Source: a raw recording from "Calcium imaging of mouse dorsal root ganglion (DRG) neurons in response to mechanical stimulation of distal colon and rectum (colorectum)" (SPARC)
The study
Mouse colorectum, spinal nerves and T12 to S1 DRGs are kept alive in warm Krebs solution, still connected. The colorectum is stimulated mechanically, then chemically, to characterise its sensory neurons and map them across ganglia.

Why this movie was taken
It is one of many routine recordings, not chosen for what it shows, so it may be uneventful. It films an L6 ganglion of mouse 20200206 (female, 16.7 weeks, saline group). VGLUT2 sensory neurons express GCaMP6f (brighter when calcium rises); only a small share of neurons serve the colon. The stimulus, inferred from the file name, is probably graded colorectal distension (15 to 60 mmHg); onset times are not recorded. Top: widefield fluorescence, reduced in size. Bottom: the same field, aligned, showing each spot's rise over its baseline relative to its surroundings (black none, white 4%), lightly smoothed in space and time. It hides whole-field changes; movement, focus shifts or debris can light it up, and rings or crescents are probably dust. 175 frames cover about 35 s (timing from this mouse's other recordings); one frame in 12 was kept, so brief events can be missed. Scale unknown.

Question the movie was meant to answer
Do any neurons in this ganglion change calcium during the recording, and if so where, when and for how long?

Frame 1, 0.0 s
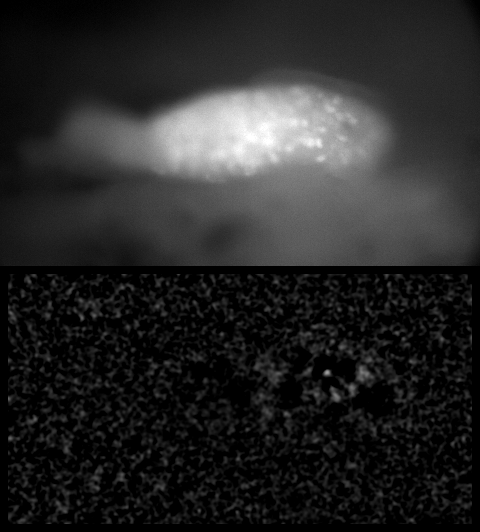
This L6 ganglion houses the cell bodies of sensory neurons, each with one axon that splits, sending one branch out to the body and one into the spinal cord. The packed somata form the bright swelling, and a dimmer bundle of axons, a root or the spinal nerve, leaves its tapered end. When the colorectum is stretched, mechanically gated channels in the endings of its afferents depolarise them and spikes travel to the ganglion. In other DRG work, spikes that invade the soma open voltage-gated calcium channels, so GCaMP6f brightens within a fraction of a second and fades more slowly as calcium is pumped out. The presumed distension therefore tests which few neurons here serve the colon and whether they respond to stretch.

Most of the ganglion appears to be at rest. Individual somata stand out best toward the end away from the nerve, but their steady brightness may reflect reporter level, resting calcium or focus as much as activity. One soma-sized spot among these cells is already modestly above its baseline, with fainter, more diffuse patches nearby. It could be a neuron with raised calcium as recording begins, perhaps firing spontaneously, but slight tissue movement could produce the same signal; its time course should help decide.

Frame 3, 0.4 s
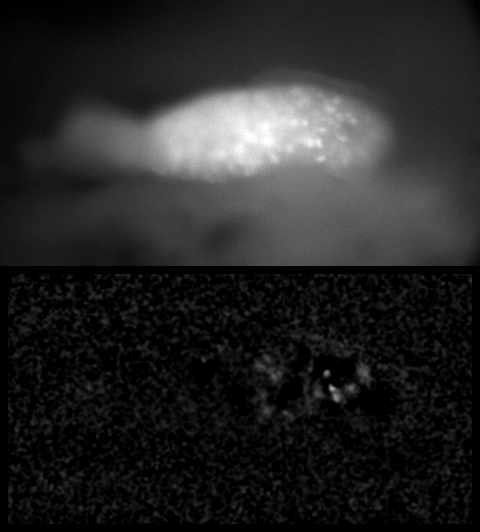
No neuron shows a calcium change that can be trusted in these 0.4 s, so the ganglion still looks at rest. A second soma-sized spot beside the first seems to strengthen until it matches its neighbour, and a fast rise is what spikes reaching a soma would give, since GCaMP6f reports the balance between calcium entering and being pumped out. But the fluorescence of that cell changes by less than about 1% here, within a couple of times its frame-to-frame noise, and the opening frame is the noisiest of the relative view. The apparent rise is therefore probably noise settling rather than a burst.

Broader patches, toward the nerve and at the ganglion's far end, become more distinct in the same step, as they would if the view were simply getting cleaner. The first spot holds steady, which would fit ongoing firing, slow clearance of an earlier load, or a cell merely brighter now than at the level taken as its baseline. The other resolved somata show no clear change, and nothing yet points to distension.

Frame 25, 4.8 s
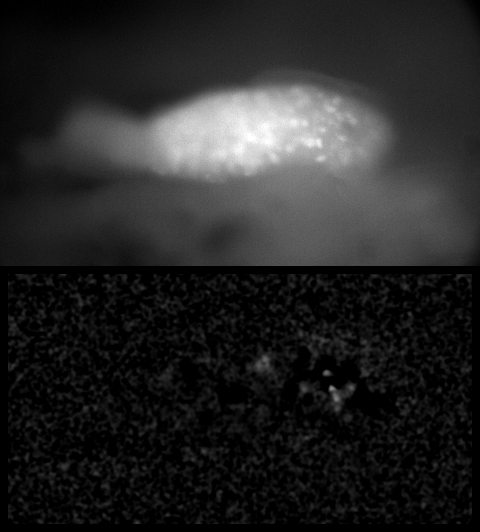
No neuron shows a clear new calcium transient in these 4.4 s, and the ganglion lies almost still, so this looks like a resting period. The two small spots persist without the rise and fall of a brief burst. In other DRG recordings a single spike's signal decays with a time constant of about 0.7 s (PMC5898788, with the slower GCaMP6s), so signal this lasting would need continued firing.

Their shapes favour a simpler reading. The round spot dims slightly and flattens into a cap, while the other stays elongated and joins neighbouring patches. Calcium entering with spikes should soon spread through the cytosol and light the whole soma, so partial outlines beside areas with no relative rise fit bright cells lying slightly off the position or focus taken as baseline. The tissue itself shifts hardly at all here, so the wavering of the diffuse patches at the far end and toward the nerve is mostly faint signal near the noise.

Tonic firing remains possible in the two spots, but no stimulus seems to have reached the ganglion yet.

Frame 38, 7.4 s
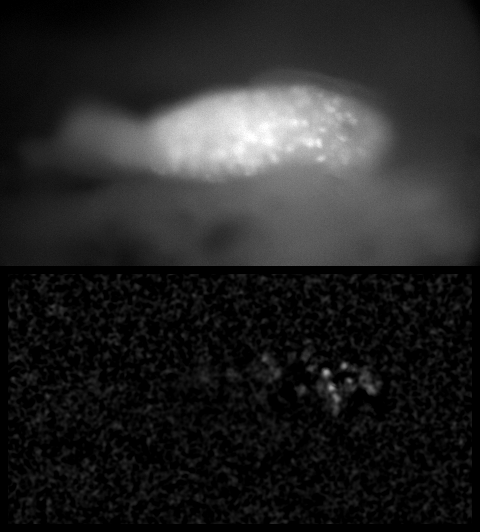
The first distension step probably begins here, and several neurons at the end away from the nerve start to gain calcium with it. Nothing is shared until about 7.0 s. Then the tissue around the ganglion dims by about 0.6% and the ganglion itself starts to shift, as expected if the filling colorectum tugs it through the attached nerve. Within the next 0.2 to 0.4 s several far-end somata rise by about 1%. Stretch-gated endings firing together would load their somata this quickly. In this kind of preparation distension comes as steps of 15, 30, 45 and 60 mmHg held 5 s each (PMC6513768), so a resting period and then an abrupt start is what the protocol predicts.

Colonic neurons are a small minority in L6, but the high-threshold ones cluster in its caudal part (PMC6513768), so a tight responding group is not in itself suspicious. The shift still contributes: the patch toward the nerve breaks up in the same step. Whether these cells hold and then decay should separate firing from displacement.

Just before this, at about 6.4 s, one small spot beside the cluster's nerve side flashes and fades within about half a second. It is brief and isolated, as a spontaneous spike or two would be.

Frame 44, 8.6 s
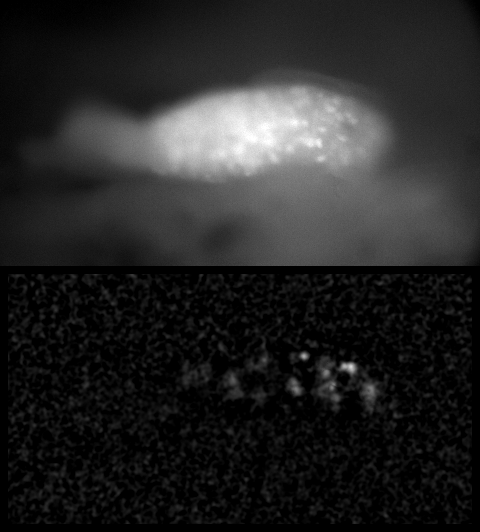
Far-end neurons are loading calcium over the first second of the probable distension step, then holding it. Their signal climbs from about 0.9% at 7.4 s to nearly 2% by 8.2 s, while the surrounding tissue has already settled into its shifted state by about 7.6 s. A rise that goes on after the tissue has stopped moving is what a train of spikes summing in the soma should give, and a shift alone should not.

Several soma-sized places take part. A compact spot toward the upper margin appears from 7.6 s, two spots merge into a bright far-end pair by 8.2 s, and the elongated second spot peaks at about 2%. They fill as whole outlines, as calcium spreading through cytosol would.

Other changes look more like displacement. The round spot that was bright at rest sinks into a diffuse patch, one newcomer gives way by 8.0 s to an area with no relative rise, and the far-end patch slides toward the lower margin. Calcium cannot carry a patch across cell boundaries, so movement and firing are probably mixed here.

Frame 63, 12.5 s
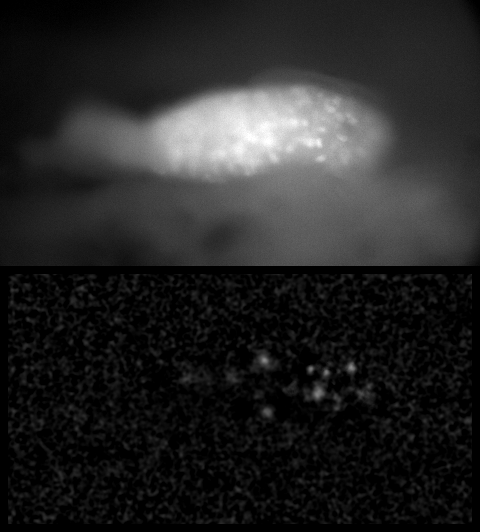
The far-end neurons stay loaded with calcium through the probable distension step and lose it as the step ends. The group holds 1 to 2% above rest until about 12.1 s, then fades together by 12.5 s, as the surrounding tissue brightens back between 11.7 and 12.3 s. About 5 s of response matches the length of a pressure step in this preparation (PMC6513768). Firing that stops when the wall relaxes would make many afferents dim together.

The cells do not follow one time course, as they would if tissue shift alone lit them. The elongated second spot sinks to its resting level by about 10.5 s and the upper compact spot fades from about 10.5 s, while the far-end pair, shrunk to one spot, and the broad patch below it hold on. The soma on the nerve side of the cluster peaks near 10 s and weakens. Endings that adapt to held stretch, beside others that fire on, would give this mixture.

Two softer neurons near mid-ganglion, close to opposite margins, also gain slightly, the lower from about 9.9 s and the upper brightest at 12.5 s. Their changes are below about 1% and do not start with the step, so they are weak candidates.

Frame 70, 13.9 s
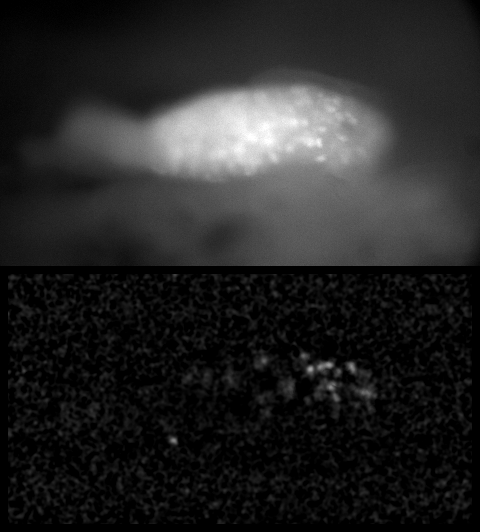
The ganglion passes through a short rest between two probable distension steps and then enters the second. Far-end neurons keep dimming until about 13.3 s, as they would while pumps clear the calcium left by the first step, and an area with no relative rise spreads among them. From about 13.3 to 13.9 s the surrounding tissue dims again, by about 1.2%, twice the earlier drop, as the tissue shifts. By 13.9 s the cluster has begun to recover with it. The gap is about 1.5 s, and the stronger tissue change would suit a higher pressure.

The mid-ganglion pair loses signal: the lower neuron mostly by 13.3 s, the upper one more slowly, becoming dimmer and broader by 13.9 s. Neither follows the step, so slow firing or drift remain equally possible for them.

A new, isolated, compact spot appears at the lower margin near the nerve between 13.7 and 13.9 s, just as the step arrives. A rapidly adapting afferent should fire exactly then, although a bright cell shifting at the edge could also light up; its decay will tell.

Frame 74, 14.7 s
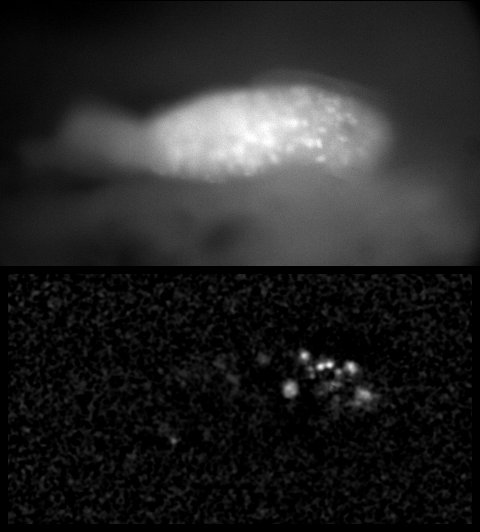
The second probable distension step now drives far-end neurons more strongly than the first. Their mean signal climbs from about 1.5 to 2.3% by 14.5 s, against nearly 2% before. The round soma on the nerve side of the cluster shows it best: it brightens in place from a faint patch at 13.9 s to a full, round cell body by about 14.3 s, then levels off. That filled outline is what calcium spreading through a soma should give, and continued spiking would sustain it.

The isolated neuron at the lower margin near the nerve behaves differently. It peaks at about 14.1 s and then dims without moving until it is barely visible at 14.7 s, while the surrounding tissue stays in its shifted state and the cluster stays bright. A rise at onset and a fall within a second fits a rapidly adapting afferent that fires as the wall is stretched and falls silent while it is held.

Compact spots in the cluster, including a pair beside the cell that was bright at rest, sharpen in the same step. Movement could add to them, but it would not explain one cell decaying while others hold.

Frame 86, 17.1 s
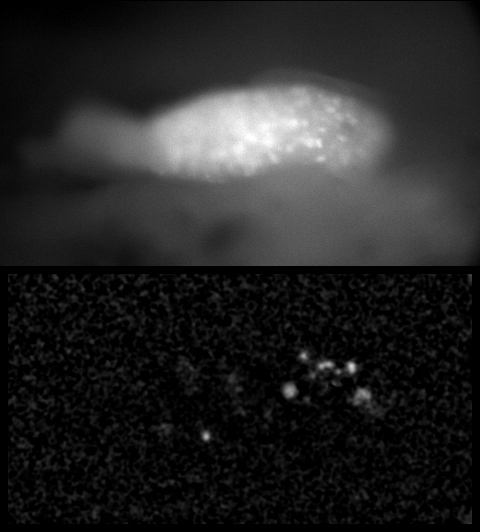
One neuron on the lower margin, in the nerve-side half of the ganglion, gains calcium over about a second and keeps it, well after the probable distension step began. It is just visible at 15.1 s, brightens in place until about 16.3 s and holds to 17.1 s at about 2%. A delayed, gradual rise fits an afferent recruited as stretch is held, with repeated spikes loading calcium faster than pumps clear it. It lies several cell widths from the spot that faded at 14.7 s, far more than the tissue moves, so the two are separate cells.

The far-end neurons remain loaded, as held stretch would require, but several are already weakening. The round soma keeps its full outline while declining from about 1.8 to 1%, and the pair beside the cell that was bright at rest dims and merges into a band. The tissue is not returning toward rest in this time, so this slow sag is more likely adaptation of the endings, with fewer spikes per second, than movement. The area without relative rise next to the pair may partly reflect residual displacement.

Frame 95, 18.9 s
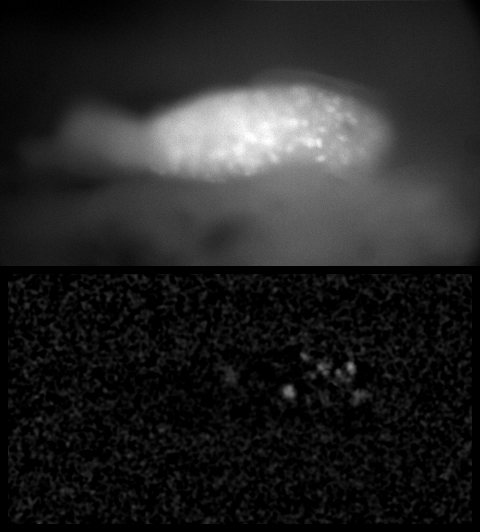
The small neuron on the lower margin completes a rise, plateau and fall in one place, a convincing calcium transient. It stays bright until about 17.5 s, then dims and is gone by 18.9 s. The fall begins nearly a second before the surrounding tissue returns, at about 18.3 to 18.7 s, so it is not produced by that movement. Firing that slows as the ending adapts, followed by pumping of calcium out of the soma, should look like this.

The far-end neurons hold until about 18.5 s and then begin to lose signal together as the probable second step is released, about 5 s after it started. The round soma has dimmed less by 18.9 s. When pressure falls, the drive to all the stretch-sensitive endings stops at once, so a shared decline is expected. The cells are still partly bright after the tissue has settled, which favours clearance of calcium over a change of position.

A faint patch along the same margin, closer to the nerve, strengthens briefly around 18.1 to 18.3 s; it is diffuse and may be edge movement.

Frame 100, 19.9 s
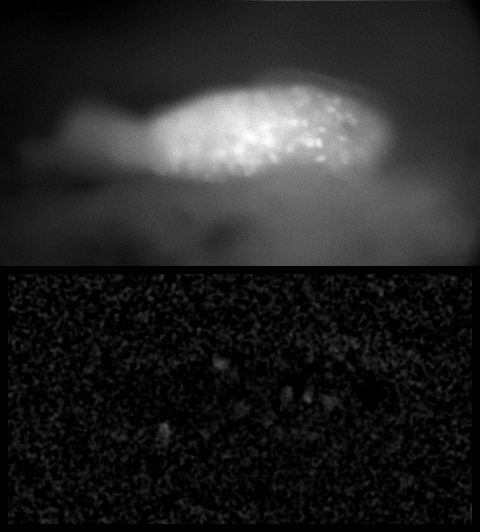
Far-end neurons clear their calcium during the rest after the second probable distension step. Their mean signal falls from about 1.6 to 0.9% between 18.9 and 19.5 s, while the surrounding tissue has already stopped changing. The fall has a time constant of roughly 0.4 s, fast but in the range of GCaMP decay in DRG somata, where about 0.7 s is reported with the slower GCaMP6s (PMC5898788). Firing that has stopped, followed by pumping of calcium, explains this better than movement does.

The round soma fades over the same second and narrows into an upright streak, and an area with no relative rise opens among the cells. These partial outlines suggest that some displacement is left over in the faint signal that remains. A small spot beside the round soma shows briefly at about 19.3 to 19.7 s, at the place that flashed near 6.4 s, so it may be a neuron firing between steps.

A streak on the lower margin near the nerve emerges at 19.1 to 19.3 s, and a mid-ganglion patch nearer the upper margin condenses by 19.5 s. Both are weak and appear as the tissue relaxes, so they are only possible responders.

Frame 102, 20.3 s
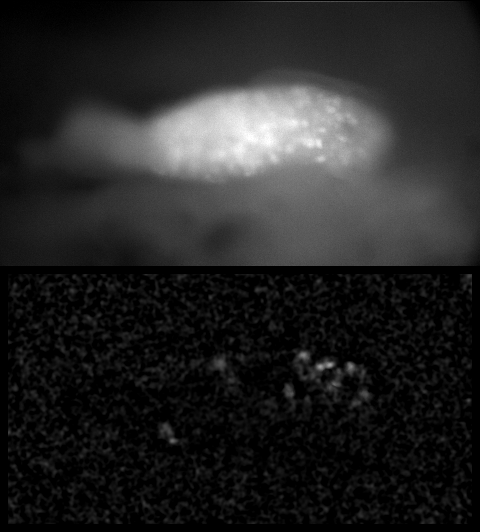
The third probable distension step begins, and neurons in the far-end cluster fire again. The surrounding tissue dims by about 2% around 20.1 s, more than at either earlier onset, as a higher pressure would predict. Only faint arcs are visible at 20.1 s, but by 20.3 s a bright pair, flanking spots and a partial ring have returned, with the round soma still a streak. The same cells fading at each release and returning at each onset is what stretch-sensitive afferents should do. The arcs and the areas with no relative rise show that the accompanying shift also shapes the pattern.

On the lower margin a small spot appears beside the streak, a little farther from the nerve. It lies where the isolated neuron flashed at 13.9 s, and again it lights up just as the step arrives, which strengthens the case that this cell signals the onset of stretch. The streak is a separate, diffuse patch that was already there.

The mid-ganglion patch holds in place through the onset, so it is not driven by the step itself; it remains a weak candidate for slower firing.

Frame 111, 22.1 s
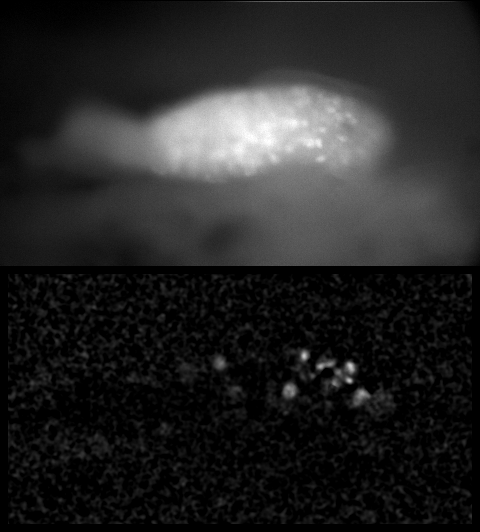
The far-end neurons load calcium again over the first second of the third probable step and then hold it. Their mean signal climbs from about 1.5% at 20.3 s to about 2.4% by 21.1 s, although the tissue's shift is essentially complete by 20.5 s. The round soma refills from a streak to a full outline by 20.9 s, peaks a little over 1% and then begins to weaken, as an adapting ending would make it do. In the cluster the bright pair becomes a band beside a sharp area with no relative rise, where residual displacement probably still contributes.

The isolated neuron on the lower margin near the nerve is gone again by about 21.1 s, while the tissue stays shifted. This repeats the short response it gave at the previous onset and fits a rapidly adapting afferent.

The mid-ganglion patch tightens into a rounded, soma-sized spot by about 20.9 s and persists, dimming slightly. It could be a neuron firing through the step, but its changes are about 1% and partly follow tissue position. The lower-margin streak fades over roughly 1.2 s, which clearance or edge movement could produce.

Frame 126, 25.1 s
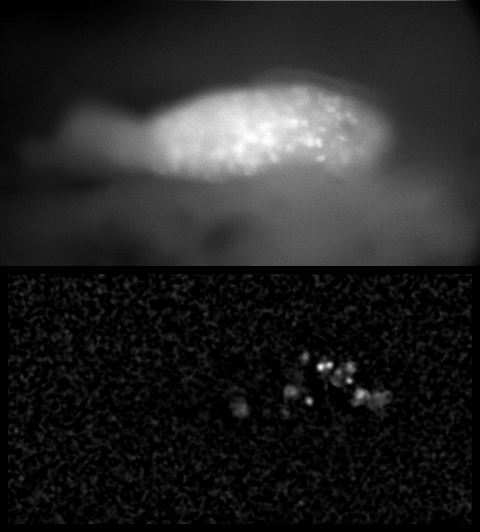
Held stretch probably keeps far-end neurons firing for the rest of the third step, though individual cells change course. The bright pair resolves again from a band and stays near 4%, while the round soma sags to near its resting level and loses its crisp outline, as if its ending adapts. A compact spot on the rim of the cluster strengthens from about 22 s and is bright by 24.5 s, and one beside the round soma strengthens from 23.7 s, where brief flashes came near 6.4 and 19.5 s. The tissue hardly moves meanwhile, so these different courses favour separate neurons firing at different rates.

The mid-ganglion neuron nearer the upper margin loses its signal by 23.1 s, in mid-step, ending a rise, plateau and fall of roughly 3 to 4 s. Clearance after firing stops is plausible. A diffuse patch nearer the lower margin grows slowly and condenses into a soft, soma-sized spot of about 1.3% by 25.1 s. Its gradual build-up is not tied to the step.

At 25.1 s the surrounding tissue snaps back, about 5 s after the step began, so the pressure has probably just been released.

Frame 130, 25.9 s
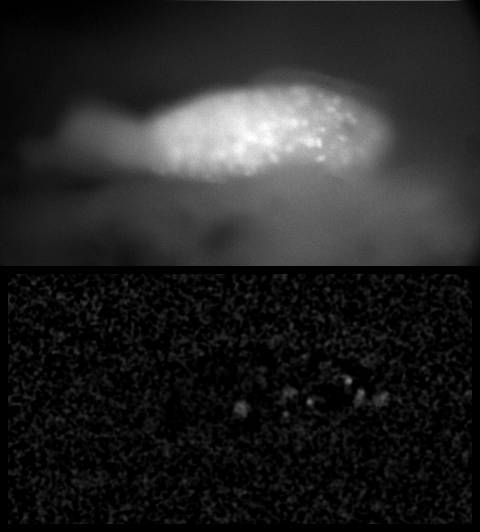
The far-end neurons dim together as the third probable step ends, and their timing points to calcium being cleared rather than to tissue moving. The surrounding tissue brightened and shifted back within one or two frames at about 25.1 s, and stayed there. The cells lag behind: their mean signal slides from about 1.9 to 1.2% by 25.8 s, with a time constant of about 0.4 s. When pressure falls the endings stop firing at once, and the somata then need several tenths of a second to pump out their calcium. The bright pair has vanished from the relative view by 25.9 s, and the round soma and the spot beside it fade too, as an area with no relative rise widens among them.

Three such epochs have now come about 6.5 s apart, each lasting about 5 s. That is the pattern of a stepped distension with short rests, and does not need a rhythm in perfusion or gut.

The soft mid-ganglion neuron nearer the lower margin keeps its signal and tightens slightly, so its firing, if any, does not depend on the step. One small spot on the cluster's rim also outlasts its neighbours.

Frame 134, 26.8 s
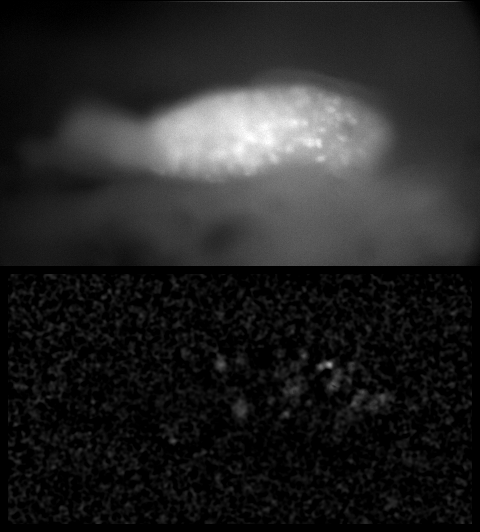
The neurons rest for about 1.5 s and then a fourth probable distension step begins. Far-end cells are nearly at their low level by 26.0 to 26.4 s, with the tissue still. Between about 26.4 and 26.8 s the surroundings dim by nearly 3% and shift, the largest change at any onset so far. A short pair of spots near the upper margin of the cluster appears at 26.6 s and is bright by 26.8 s, with broad patches returning around it. The order of events, tissue first and cells within about 0.2 s, repeats the earlier onsets and fits afferents driven by the same stretch.

The soft mid-ganglion neuron holds through the rest, then dims and blurs slightly by 26.8 s, while a soma-sized spot emerges nearer the upper margin at 26.6 s, where one faded at 23.1 s. These two cells change by only about 1% and in opposite directions as the tissue moves, so a tilt exchanging their signals is as likely as separate firing.

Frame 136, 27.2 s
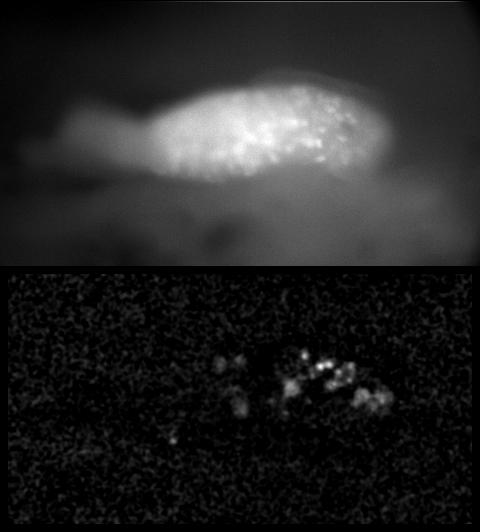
Stretch-sensitive neurons respond again to the probable fourth step. The far-end cells climb together from about 1.5 to 2.3% between 26.8 and 27.2 s: the pair, the ring of spots beside it and the broader far-end patches all strengthen, and the round soma refills from a diffuse patch to about 2%. Because the same somata have now brightened at four successive onsets, a shared afferent volley explains them well. The sharp areas with no relative rise between cells show that some displacement remains mixed in.

The small neuron on the lower margin near the nerve lights up in the same step, at 27.0 to 27.2 s. It occupies the same place as at 13.9 and 20.3 s and again appears only at onset, so it looks like one rapidly adapting afferent rather than a chance burst.

The upper mid-ganglion spot dims slightly as a companion beside it strengthens, which could be tissue shift or a second neuron. The softer neuron nearer the lower margin persists, still compatible with slow firing but not locked to the steps.

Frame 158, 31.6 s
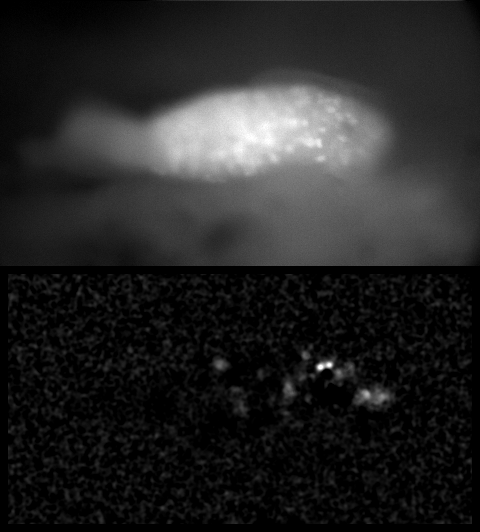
Far-end neurons stay loaded with calcium for the whole of the probable fourth step, and they differ in how they adapt. The pair remains at or above 4% for over 4 s, its strongest response of the four, as two steadily firing slowly adapting afferents would. The round soma peaks above 2% near 27.4 s and falls below 1% by 29 to 30 s, although the tissue stays in its shifted state until about 31.4 s. It narrows to an upright streak as it fades, so a little displacement may colour its outline. The ring beyond the pair breaks up, and the far-end patch holds. The lower-margin neuron near the nerve is gone by 28.0 s, again within about a second of onset.

The area with no relative rise beside the pair widens to 31.6 s. It lies over the cell that was brightest at rest, which has been dimming slowly through the recording.

Near the upper margin of mid-ganglion, the spot farther from the nerve fades by 29.4 s and its neighbour strengthens from 30.2 s; two neurons firing in turn or a small tilt could do this. The softer neuron nearer the lower margin wavers without following the step.

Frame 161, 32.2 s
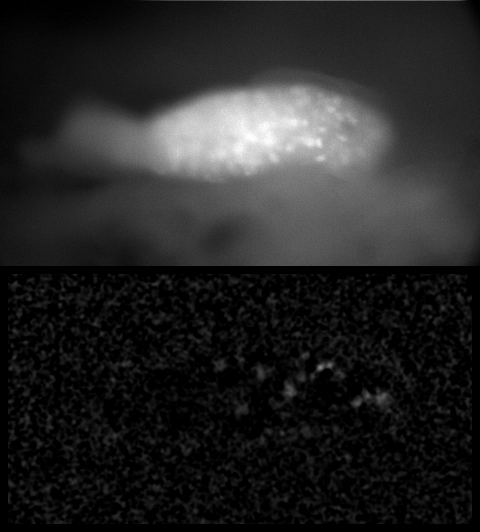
The fourth probable step ends, and the neurons' calcium falls after the tissue has already moved back. The surroundings brighten and the ganglion shifts between 31.4 and 31.8 s. The cells lag: the pair holds to 31.8 s and then loses much of its signal by 32.2 s, the far-end patch dims and breaks into smaller spots, and the upper mid-ganglion spot weakens. A shared loss is expected when pressure is released and all the driven endings fall silent together, and the delay is what pumping calcium from the somata requires.

The epoch lasted about 5 s and began about 6.5 s after the one before it, as in a four-step distension with short rests. The tissue change at its onset was the largest of the series, consistent with the highest pressure.

The round soma's streak dims less and keeps about 1% at 32.2 s. A faint patch between the upper mid-ganglion spot and the cluster strengthens slightly, which is more likely to be the tissue settling.

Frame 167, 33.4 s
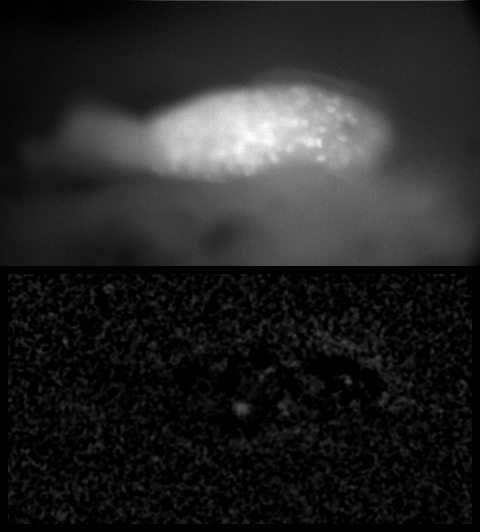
Far-end neurons finish clearing the calcium loaded during the probable fourth step. The pair is gone from the relative view by 32.8 s, the far-end patch nearly so by 33.0 s, and the round soma returns to its resting level as its streak spreads into a faint patch. The surrounding tissue is nearly steady throughout, so this decline is unlikely to be movement. Some cells stay about 1 to 2% above their opening level, where residual displacement, slow drift or leftover calcium could each contribute. An area with no relative rise widens among them, and a faint haze follows the upper far-end margin.

The soft neuron nearer the lower margin tightens from a faint patch at 32.8 s into a round soma by 33.0 s and holds to 33.4 s. It also stood out near 25.9 s, when the cluster had just been released. With about 1% of signal that changed only slowly before, it may be a steadily firing cell that becomes easier to see when its neighbours dim. Another spot, nearer the upper margin and the nerve, peaks around 33.0 s and fades by 33.4 s, too weak to identify firing.

